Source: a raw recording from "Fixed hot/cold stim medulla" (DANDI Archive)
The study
The authors image live larval zebrafish by two-photon microscopy while the water flowing past is warmed and cooled, to ask how neurons of the medulla represent hot and cold.

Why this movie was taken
Planes through the hindbrain were recorded one after another, each in its own run of the same temperature sequence. This is plane index 6 of fish 89 (7 days, nac -/-; Elavl3-H2B:GCaMP6s), aimed at the medulla; neighbouring regions may be in view. Each small spot is a neuronal nucleus, brighter when its neuron is active. One grey panel, 171 frames, each a 6.3 s average of 15 raw frames, 0-1068 s; 0.893 µm per pixel. Approximate water temperature: 25 °C at the start; 18 by 77 s; 25 by 101 s; 31 by 160 s; 29 by 194 s; 34 by 213 s; about 32.5 from 250 to 318 s; 18 from 408 to 495 s; 25 from 538 to 624 s; 32-33 from 651 to 739 s; 25 by 802 s; 18 from 918 to 969 s; 30 by 1003 s; 25 by 1049 s; 32 at the end. Averaging hides fast events; there is light smoothing, fixed contrast and no motion or bleaching correction, so focal drift can mimic brightness changes. Orientation may be rotated or mirrored.

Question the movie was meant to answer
Does the brightness of any nuclei change with water temperature, and if so which, where and when?

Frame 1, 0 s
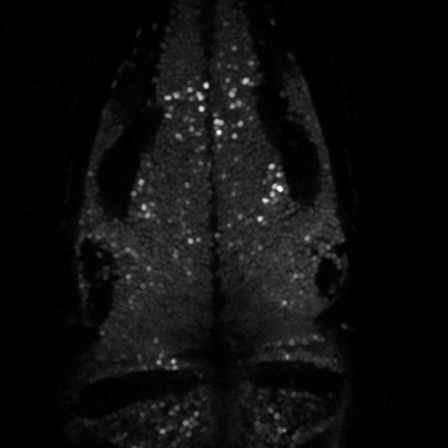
This is the hindbrain of a seven-day zebrafish larva, with two halves mirrored across a midline that contains few nuclei. The tapering end is probably the caudal medulla, and the broad end reaches toward the cerebellum and midbrain. Because the calcium indicator is tethered to histone, each neuron reports from its nucleus, so fibre-rich neuropil stays dark, probably including the large lateral gaps. Spikes raise calcium, which reaches the nucleus and brightens the sensor; nuclear signals rise and decay over seconds, so this readout follows sustained drive better than single spikes.

In other larval zebrafish work, trigeminal sensory neurons carry skin temperature into the hindbrain, where different cells follow heating or cooling, some the level and some its rate of change. The coming sequence tests for such responses, and its repeats help separate them from spontaneous activity or drift.

At 25 °C, before any change, most neurons are uniformly dim, consistent with low calcium. A minority are bright: a bilateral group in the tapering medulla, a cluster along each lateral edge of the mid-hindbrain, and scattered cells beyond the broad end. They may be tonically active, perhaps for posture, eye position or arousal, or simply rich in indicator. One frame cannot show that any of them senses temperature.

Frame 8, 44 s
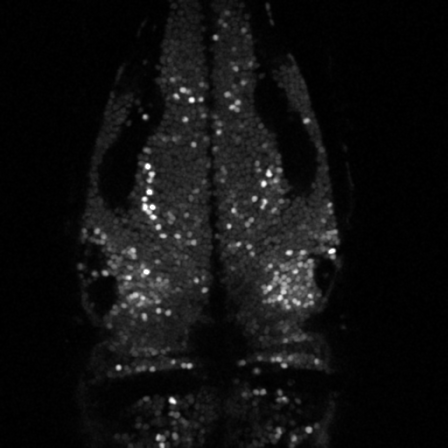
A dense population of neurons in the broad, rostrolateral hindbrain is being recruited on both sides, more strongly on one. Its nuclei are mostly dim at 13 s, faintly bright by 25 s, then climb until dozens stand out at 44 s. Because the tissue is nearly still from 31 to 44 s, this late rise is probably calcium, not a new focal plane. Many neighbours rising together suggests shared, sustained input. The water is heading to 18 °C by 77 s, so cold-driven input, perhaps relayed from trigeminal afferents, is a good candidate. Arousal, a motor bout or a response to scan onset remain possible until the change reverses on warming and repeats.

The lateral mid-hindbrain clusters differ: one brightens mainly by 25 s and then holds, while the tissue outlines were shifting, so drift may have brought other cells into focus. The same caution applies to the partly faded caudal medullary group.

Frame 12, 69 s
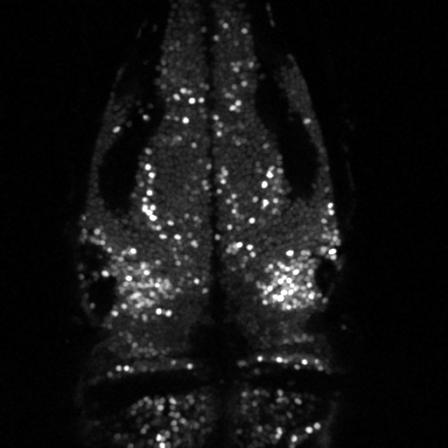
The rostrolateral hindbrain population is being driven harder as the water cools. From 44 to 69 s its already active nuclei brighten step by step and dim neighbours join them on both sides, still more strongly on one. A slow climb without a plateau fits input that grows as temperature falls, but steady input could look similar because nuclear calcium signals accumulate. The hindbrain outlines hold still and most surrounding nuclei brighten only slightly, which argues against focal drift or a general temperature effect on the sensor as the main cause.

Recruitment also spreads more sparsely. Small groups beside the midline and in the medial hindbrain strengthen mostly after 57 s, and more neurons light up beyond the broad end, probably in the midbrain. These later cells may receive relayed cold signals, or reflect arousal or motor activity. The lateral mid-hindbrain columns are not steady either. The dimmer one climbs clearly by 69 s, while the brighter one sits so near the top of the display range that a further rise could not show. They may be tonically active with some cooling drive added. Warming after 77 s will test whether the main response reverses.

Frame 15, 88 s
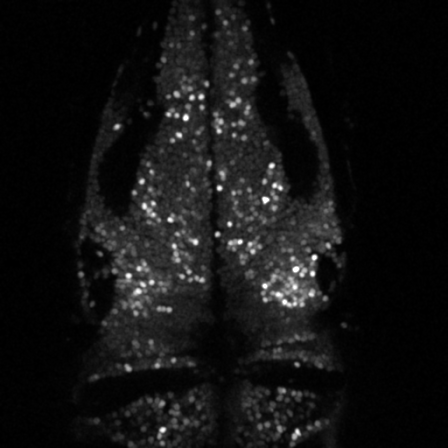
The rostrolateral hindbrain population passes its peak close to the coldest water, the first hint that its drive may reverse on warming. It stays strongly active at 75 s, then weakens on both sides by 82 s and clearly by 88 s, with the stronger side still leading. Withdrawal of cold-driven input as the water heads back to 25 °C could explain this, with slow nuclear calcium clearance leaving many nuclei bright.

The reversal is not yet clean. Between 82 and 88 s the tissue outlines and the pattern of nuclei in the cerebellar and midbrain bands also change, so the focal plane has probably moved. The lateral mid-hindbrain columns fade on both sides too, either because their cells left focus or because a cooling-linked part of their drive fell.

Meanwhile more nuclei appear bilaterally in the caudal medulla. Medial groups stay bright as well, but several were already building during the cooling, so their activity is not clearly a response to warming. The newly visible cells may be warming-driven, rebounding from inhibition, or simply in focus; only later warmings can separate these.

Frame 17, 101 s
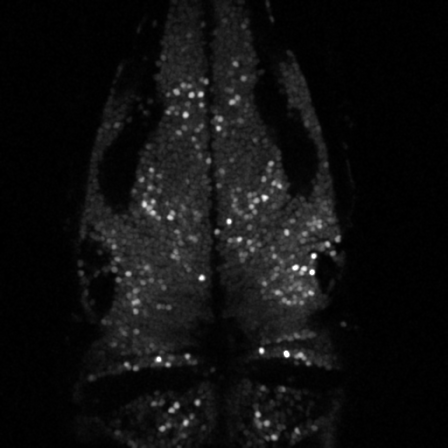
The rostrolateral hindbrain population is switching off as the water returns to 25 °C. Its nuclei dim step by step on both sides through 94 and 101 s. This decline is probably real calcium clearance, because recognisable cells, such as a short row of three, fade in place while surrounding anatomy stays nearly fixed. Rise with cooling and fall with warming fit cold-driven input, though one cycle cannot exclude a passing arousal state. A few neurons beside the lateral gap stay bright, so they may have other drive or slower clearance.

The medial groups and much of the caudal medulla fade too. The caudal cells' brief appearance therefore argues against a sustained warmth response; a transient response to the reversal, motor activity or focus remain possible.

Against this decline, several nuclei in the probable cerebellar band brighten bilaterally by 94 s, and one beside the midline by 101 s. Warming may excite them, but the altered midbrain pattern leaves a small focal shift possible.

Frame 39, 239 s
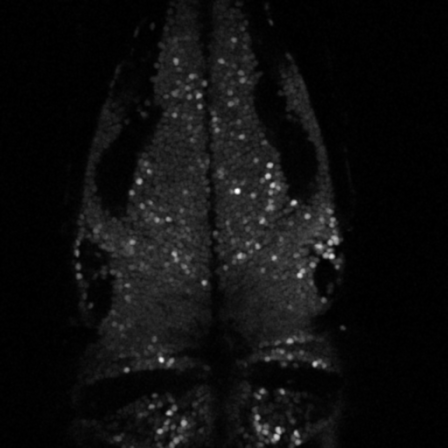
The rostrolateral hindbrain population has switched off and stays almost silent through warming, which strengthens the case for cold-driven input. Its nuclei are mostly dim by 126 s and quieter still by 170 s. Focus shifts at 126, 144 and 195 s, but at 170, 214 and 239 s the anatomy resembles that at 101 s, so focus alone does not explain the loss. It also ignores a fall of about 2 °C from 31 to 29 °C between 160 and 194 s, so any small cooling is not enough; the drop, its rate or the temperature reached must matter.

Smaller groups appear near the hot water. A compact paramedian cluster on the weaker side becomes visible by 163-170 s, weakens by 195 s after the brief cooling, and returns by 214 s in hotter water. Neurons bordering the rostrolateral gap, strongest on one side, are modestly bright at 170 s; a pair beside the gap flares by 214 s, and a tight cluster at its edge brightens by 239 s. Heat-driven input is a candidate for both, but the focal plane moves at similar times.

Cerebellar rows brighten during the 25 to 31 °C ramp until about 170 s, then respond less to the hotter step, so any warming link is partial.

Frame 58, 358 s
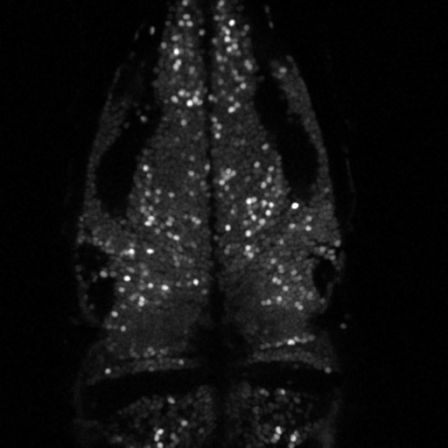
The rostrolateral hindbrain population is being recruited again as the water cools, this time long before it is cold. A few of its nuclei glow on both sides by 339 s, near 29 °C, and more stand out by 358 s, near 26 °C. The tissue holds nearly still between those times, so calcium explains the rise better than focus. The repeat makes a passing arousal state less likely, and the early start suggests these neurons respond to falling temperature, not only to absolute cold.

Before that, while the water sat steady at 32.5 °C, a burst swept the hindbrain. At 289 s dozens of neurons in the oblique mid-hindbrain rows, both lateral columns and the caudal medulla lit up together, smeared along the body axis, and the focal plane jumped. A swim or struggle, with movement of the tissue, is the likeliest cause. The oblique rows stayed active afterwards and surged again at 314-320 s, so motor or arousal drive explains them better than slow heat coding. The rostrolateral population did not join this burst.

The gap-edge cluster had dimmed by 251 s despite continued warmth, weakening a sustained heat response. Dozens of caudal medullary neurons brightened by 358 s, perhaps through cooling-evoked or motor drive.

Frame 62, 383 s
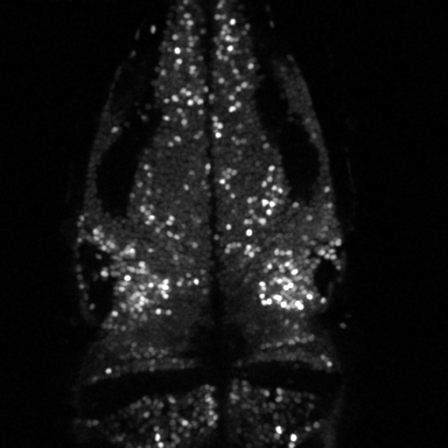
The rostrolateral hindbrain population is now strongly driven on both sides as the water cools to 22 °C. Its active nuclei brighten and dim neighbours join them step by step from 364 s, mostly while the anatomy holds still, until dense groups stand out at 383 s. In the first cooling, dozens of these neurons were already active at 22 °C, but they are clearly brighter now; at 25 to 24 °C the contrast is sharper still, with a dense response forming now and almost none then. This slope is steeper, about 0.16 °C per second against 0.11, and starts from warmer water, so the stronger response suggests sensitivity to cooling rate, total drop or recent warmth as well as absolute cold.

The oblique mid-hindbrain rows do not join this climb: some cells strengthen while others fade, so they are probably not part of the same cooling-driven group. Neurons rimming the rostrolateral gaps brighten by 383 s, which makes a heat interpretation doubtful unless these are different cells. Midbrain nuclei beside the midline also emerge after 371 s, perhaps through relayed or arousal input, but a small late focal shift may contribute there and in the caudal medulla.

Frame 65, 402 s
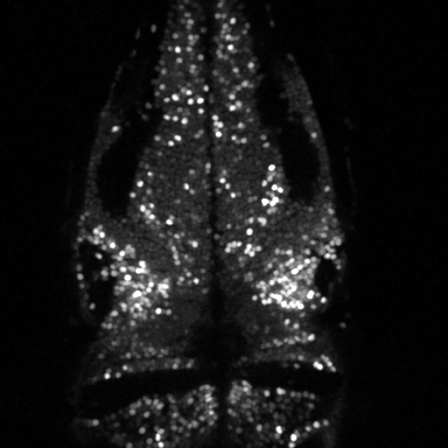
The rostrolateral hindbrain population is still gaining activity as the water falls to roughly 19 °C. More of its neurons join on both sides, filling the spaces between those already active, especially on the stronger side. The optical plane shifts slightly by 396 s, so some newly visible nuclei may simply have come into focus. From 396 to 402 s, however, matching cells brighten in place, so the late rise is probably calcium. Continued input and slow accumulation of nuclear calcium could both produce it. The coming hold at 18 °C should separate the two codes: neurons reporting cooling rate should fade, and those reporting cold should stay active.

Activity also rises outside this group. A lateral cerebellar cluster and midbrain neurons beside the midline strengthen from 396 to 402 s, consistent with relayed cold drive, arousal or motor signals. The caudal medulla and lateral column stay active without a comparable surge, so the response is regional rather than a uniform effect of cold on the sensor.

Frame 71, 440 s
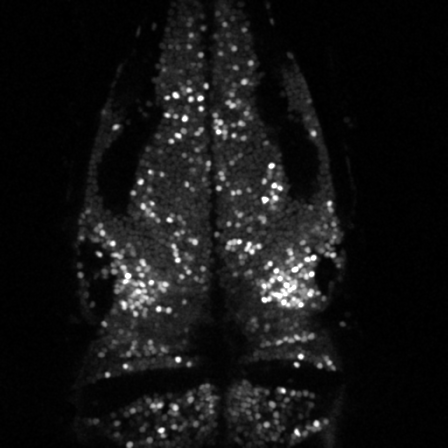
The rostrolateral hindbrain population is splitting into two behaviours now that cooling has stopped and the water holds at 18 °C. Many weaker neurons fade on both sides from about 415 s, so the dense groups thin out, while a core of recognisable cells, larger on the stronger side, stays bright to 440 s. In the first cycle, rewarming visibly dimmed the population within about 25 s. Persistence some 30 s into the hold therefore suggests continuing cold drive rather than calcium left over from cooling. The fading cells may report falling temperature, or adapt to cold; slight focus change could remove some of them.

Neurons rimming the rostrolateral gaps also fade, so their recent activity was probably cooling-related and transient. A cerebellar row strengthens until about 415–421 s and then declines, while single cerebellar cells switch on and stay bright. The caudal medulla and midline midbrain dim too, but their altered texture makes focal drift a serious alternative there.

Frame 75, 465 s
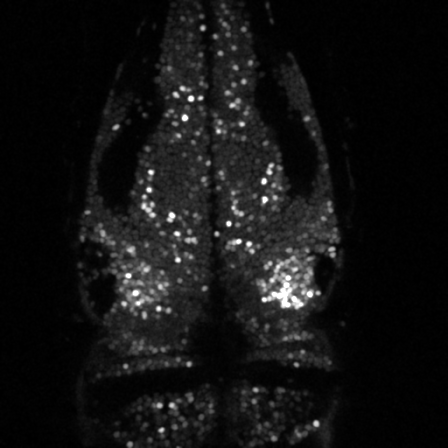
The rostrolateral hindbrain population is still active nearly a minute into the 18 °C hold, strengthening the case that part of it reports cold itself rather than cooling alone. Several recognisable core neurons stay bright on both sides from 440 to 465 s. The two sides diverge, though: on the stronger side one dense patch fills in until its nuclei nearly merge, although that side as a whole dims slightly, while many neurons on the other side soften and fade more. Unequal adaptation could produce this, but a slow, tilted focal drift is at least as likely, because tissue edges and cerebellar bands change and new nuclei appear beside fading ones.

Medially, a neuron beside the midline that was bright during the first cooling, and again early in this one, re-activates abruptly at 446 s and stays bright while its surroundings barely change. This is probably real firing. Its episodes begin at different temperatures, which favours internal or motor drive over temperature. The oblique rows thin gradually, and the single cerebellar cells I described as staying bright now fade; drift may contribute to both.

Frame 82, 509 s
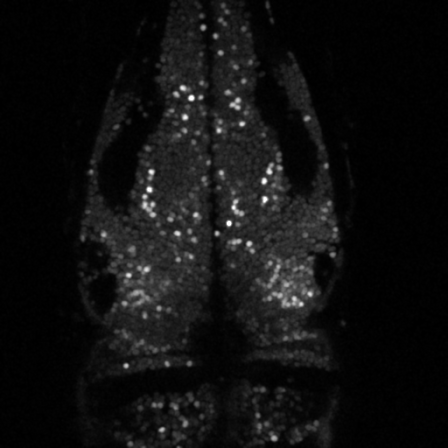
The rostrolateral hindbrain population is losing its drive almost as soon as warming begins. A core stayed active on both sides through the hold at 18 °C, though it weakened somewhat on the stronger side. From 496 to 509 s both sides then dim sharply, while the midline neurons and lateral column stay bright in nearly unchanged anatomy, so calcium clearance explains this better than focus. By interpolation the water is still only about 20 °C, yet many cells are dimmer than at 22 °C during cooling. Slow nuclear clearance should have the opposite effect, so temperature level alone cannot set their activity. Warming probably withdraws excitation or adds inhibition, on top of a sustained cold response that partly adapts.

One neuron bordering the rostrolateral gap on the stronger side flares by 490 s, before warming, then fades by 509 s, suggesting spontaneous or motor-related firing. The midbrain dims too, but its altered pattern leaves drift possible.

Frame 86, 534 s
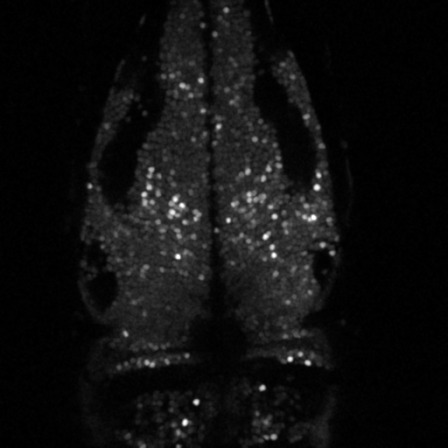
The rostrolateral hindbrain population is switching off on both sides before the water is back to 25 °C. Its dense groups fade stepwise from 509 to 521 s, and only scattered cells remain by 534 s, completing a second cycle of recruitment by cooling and release by warming. The last cells to go probably reflect slow calcium clearance.

As this drive falls, bilateral mid-hindbrain groups strengthen. Neurons on the weaker side form a bright cluster by 521 s and hold it at 528 s, while the other side fills in more by 534 s. Small medial groups also appeared during the first rewarming, so warming-evoked input or rebound from cold-related inhibition gains support. Two neurons near the stronger cold group and several lateral cells also brighten by 528 s.

The caudal medulla and a bright midline neuron dim, and cerebellar rows brighten bilaterally by 534 s. However, tissue texture changes at 534 s, so focus may explain part of these late changes.

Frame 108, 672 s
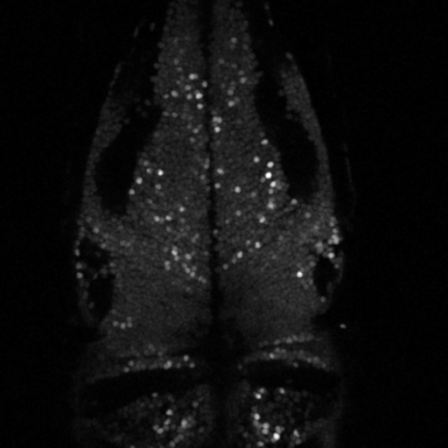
The rostrolateral hindbrain population stays quiet, as expected if cooling drives it: after the water reaches 25 °C, its dense groups do not return, and heating to about 33 °C does not recruit them.

The mid-hindbrain groups that strengthened during rewarming were transiently active. They are largely dim at 628 s, although the plane broadly matches 534 s, so focus alone is unlikely to explain the loss. Warming-evoked input or rebound after cold fits better than sustained warmth, though a motor bout remains possible.

As the water becomes hot, several groups reappear together. The compact paramedian cluster on the weaker side brightens from about 30 °C and is clear at 647-672 s, as it was in the first heating. Neurons along the medial border of the caudal lateral gap on one side brighten, and clusters beside the rostrolateral gaps return. Cerebellar rows brighten on both sides from 641 to 660 s and fade by 672 s, which suggests drive by the rise rather than by heat itself; however, one row also flared at 584-622 s in steady 25 °C water. The tissue outlines shift between 628 and 647 s toward the plane of the earlier heating, so a focus that follows temperature could make cells appear heat-linked without changing their firing.

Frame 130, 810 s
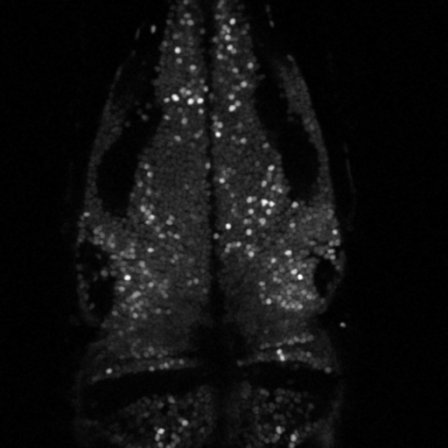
The rostrolateral hindbrain population is recruited by cooling for a third time, before the water becomes cold. A few nuclei glow by 766 s, a patch on the stronger side by 785-792 s (about 27 °C), and dense groups on both sides by 810 s, near 25 °C. At this same temperature they were quiet after rewarming, so temperature level alone cannot explain their drive; falling temperature, or contrast with recent warmth, probably starts it.

Mid-hindbrain groups, including the oblique rows, light up on both sides in abrupt, short episodes: one at 697-704 s that is over within about 6 s, another at 741 s, then renewed activity at 754-760 s with nuclei smeared along the body axis. The focal plane jumps with several of them. The water changes only slowly across the first two, so motor bouts or arousal explain these episodes better than slow heat-driven input, as after the burst in the previous warm hold. They thin as the water cools. Cells bordering the caudal gap vary with them, so their heat link remains weak.

Many caudal medullary neurons brighten by 785-810 s, as in the previous cooling, supporting cooling-linked or associated motor drive, though the plane has shifted slightly.

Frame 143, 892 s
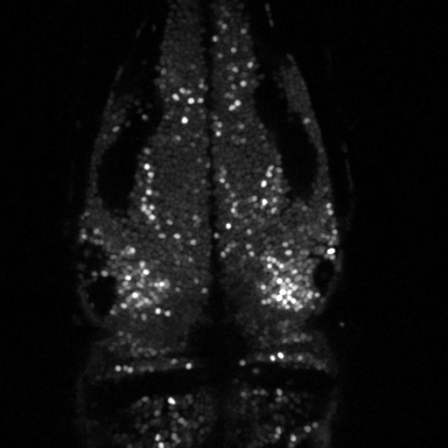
The rostrolateral hindbrain population responds in two bouts, releasing and then re-engaging. Its neurons fade on both sides from 823 to 854 s, leaving a sparse remnant, then recruit explosively: faint at 867 s, dense by 880 s and brilliant by 892 s, strongest on the usual side. The plane shifts around 854 s, so some of the loss may be focus, but the later surge occurs in place, so it is probably calcium.

The temperature record explains both phases. The water only drifts from 25.5 to 24.4 °C between 802 and 863 s, then cools at about 0.12 °C per second. The neurons therefore let go when cooling nearly stops, although the water keeps getting slightly colder, and surge within about 10-15 s of its resumption. Falling temperature drives this response more than temperature level; cold below a threshold may add to the second, larger bout.

The lateral columns brighten too, but far less, which hints at a weaker cooling input on top of their continuing activity. Caudal medullary neurons dim, especially on one side, and do not join the surge, which weakens their cooling link. A small medial group on the stronger side does brighten by 892 s, possibly through relayed or motor drive.

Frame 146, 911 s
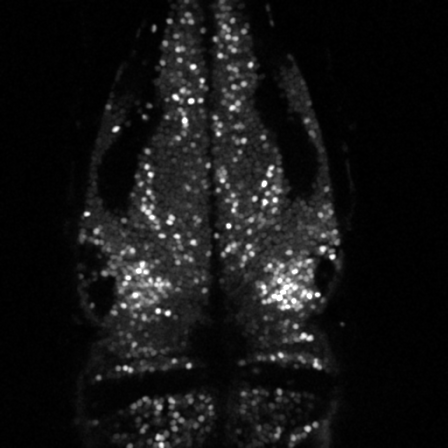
The rostrolateral hindbrain population is nearing its maximum as the water approaches 18 °C. More cells strengthen until 905 s, especially toward the lateral gap on the stronger side, then the group changes little. Some cells at its caudomedial edge dim by 898 s, through adaptation or a small focus change. Medial groups on both sides build more gradually through 911 s, consistent with relayed input.

A different, much faster event then recruits the caudal medulla. Its neurons stay sparse through 905 s, but dozens light up on both sides by 911 s, together with cerebellar and midbrain cells. Landmark cells and the rostrolateral cluster stay in place, so synchronous firing is more likely than a focus jump, though slight axial movement could add cells. Two deeper-numbered planes of the same fish (13 and 15), recorded in separate runs, show a widespread jump at the same moment, near 19 °C. That timing ties the event to the end of cooling rather than to chance. It could be a swim, struggle or arousal that cold reliably triggers, or a direct response past a cold threshold; no behaviour is recorded here. The caudal medulla's earlier brightening during cooling may have the same origin.

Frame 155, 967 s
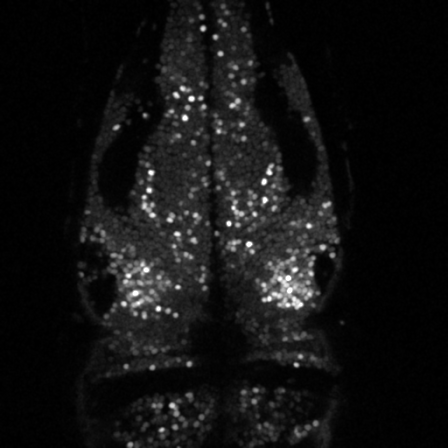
The rostrolateral hindbrain population adapts partly while the water stays at 18 °C. Its neurons peak on the stronger side at about 917–930 s, as cooling ends, then dim gradually through 967 s. Many remain bright on both sides, although some 50 s of constant cold have passed and warming has not yet begun. This repeats the second cold hold: falling temperature probably adds a transient drive to a smaller, sustained response to cold itself.

The caudal medullary burst subsides more completely. Its cells fade over tens of seconds, leaving scattered active neurons, while a small group further rostral stays bright. A single swim would probably clear sooner, so repeated motor bouts, waning arousal or an adapting cold response fit better, though a slight focus shift around 942 s may remove some cells.

A short row of probable cerebellar neurons beside the stronger cold group flares by 917 s, holds to 930 s, then fades almost completely. The same row brightened at 402-427 s, when the previous large cooling reached 18 °C, and faded during that hold too. The repeat suggests a transient cooling or cold-arrival signal, relayed or motor-related, rather than sustained cold.

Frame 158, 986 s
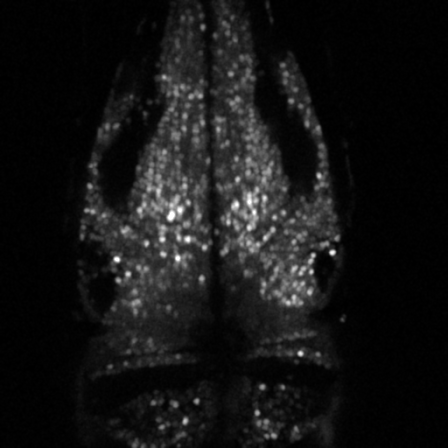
The rostrolateral hindbrain population loses its cold drive as warming begins. Its neurons dim on both sides from 967 to 980 s, faster on the weaker side, while landmark cells of the lateral column stay in place. The decline is therefore probably real, and for a third time release starts while the water is still near 20 °C.

At 986 s, near 23 °C, a sudden event sweeps the hindbrain. Hundreds of previously dim nuclei appear bright on both sides, from the caudal medulla to the mid-hindbrain and along the lateral strips, whereas the midbrain does not join. Such bilateral recruitment suggests a vigorous swim or struggle, perhaps triggered by warming that is now the fastest of the sequence, about 0.4 °C per second. Two other planes of the same fish (1 and 13), recorded in separate runs, show a similar sweep within about 6 s of this point, which supports a thermal trigger. However, nuclei are smeared along the body axis and the lateral column is no longer recognisable, so the tissue probably moved during this average and another plane may contribute. Movement itself would fit a struggle, but these are not yet warm-coding cells; persistence in a still plane would support real activity.

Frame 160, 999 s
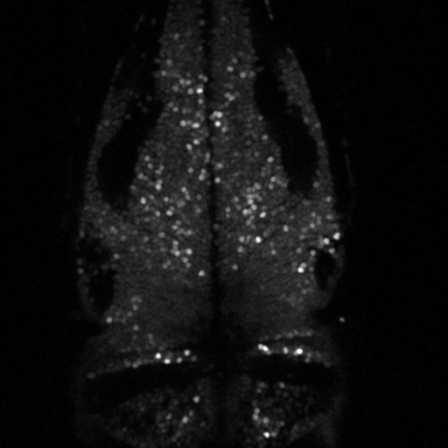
The hindbrain-wide recruitment subsides within about 13 s, even as the water warms to roughly 28 °C. Dozens of medullary and lateral-strip neurons are already dimmer at 993 s, and most are quiet by 999 s. Several mid-hindbrain cells can be followed through all three averages, with a small shift along the body axis, so this is largely one plane and the burst was probably real firing, blurred by movement. Its brevity during continued warming fits a swim or struggle better than warmth coding, with nuclear calcium now clearing.

The rostrolateral hindbrain population empties too, leaving a few cells beside the gap and a small group on the weaker side, so its third release is nearly complete.

Against this decline, paramedian caudal medullary neurons strengthen, and cerebellar rows brighten on both sides by 999 s. Similar cerebellar rises accompanied the rewarmings near 101 and 534 s and the heating ramps near 170 and 650 s. The rows also brightened near the end of the large coolings, so they may signal temperature change in either direction, or arousal that accompanies it; post-motor activity or a small focus change remains possible.

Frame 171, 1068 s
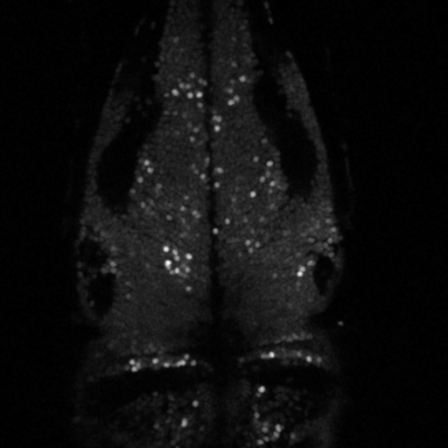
The rostrolateral hindbrain population responds only weakly to a brief, shallow cooling from 30 to 25 °C. A faint patch glows on the stronger side at 1043 and 1055 s and is gone by 1068 s after rewarming, matching its established sign. However, the midline tissue and neighbouring nuclei also change at 1043 s and return by 1068 s, so the plane shifted and could hide or create some of this response. The weakness need not mean adaptation: after a similar drop of about 5 °C, the larger coolings had also recruited only a few of these cells, and dense groups came later. Near 25 °C those coolings had already fallen 7 °C or more, so the accumulated drop probably matters as well as cooling rate.

The burst's mid-hindbrain activity has largely cleared by 1011 s. A compact paramedian cluster, mainly on the weaker side, stays active to 1030 s, fades by 1043 s as the water cools and the focus shifts, returns at 1062 s near 30 °C, and at 1068 s is brighter than in the similar plane at 1030 s. As in both earlier heatings, it appears only above about 29 °C or shortly after, so renewed warmth may drive it, but motor activity or focus remains possible. Cerebellar rows dim by 1024 s; one side revives during cooling and the other at 1068 s, so their warming link stays weak.

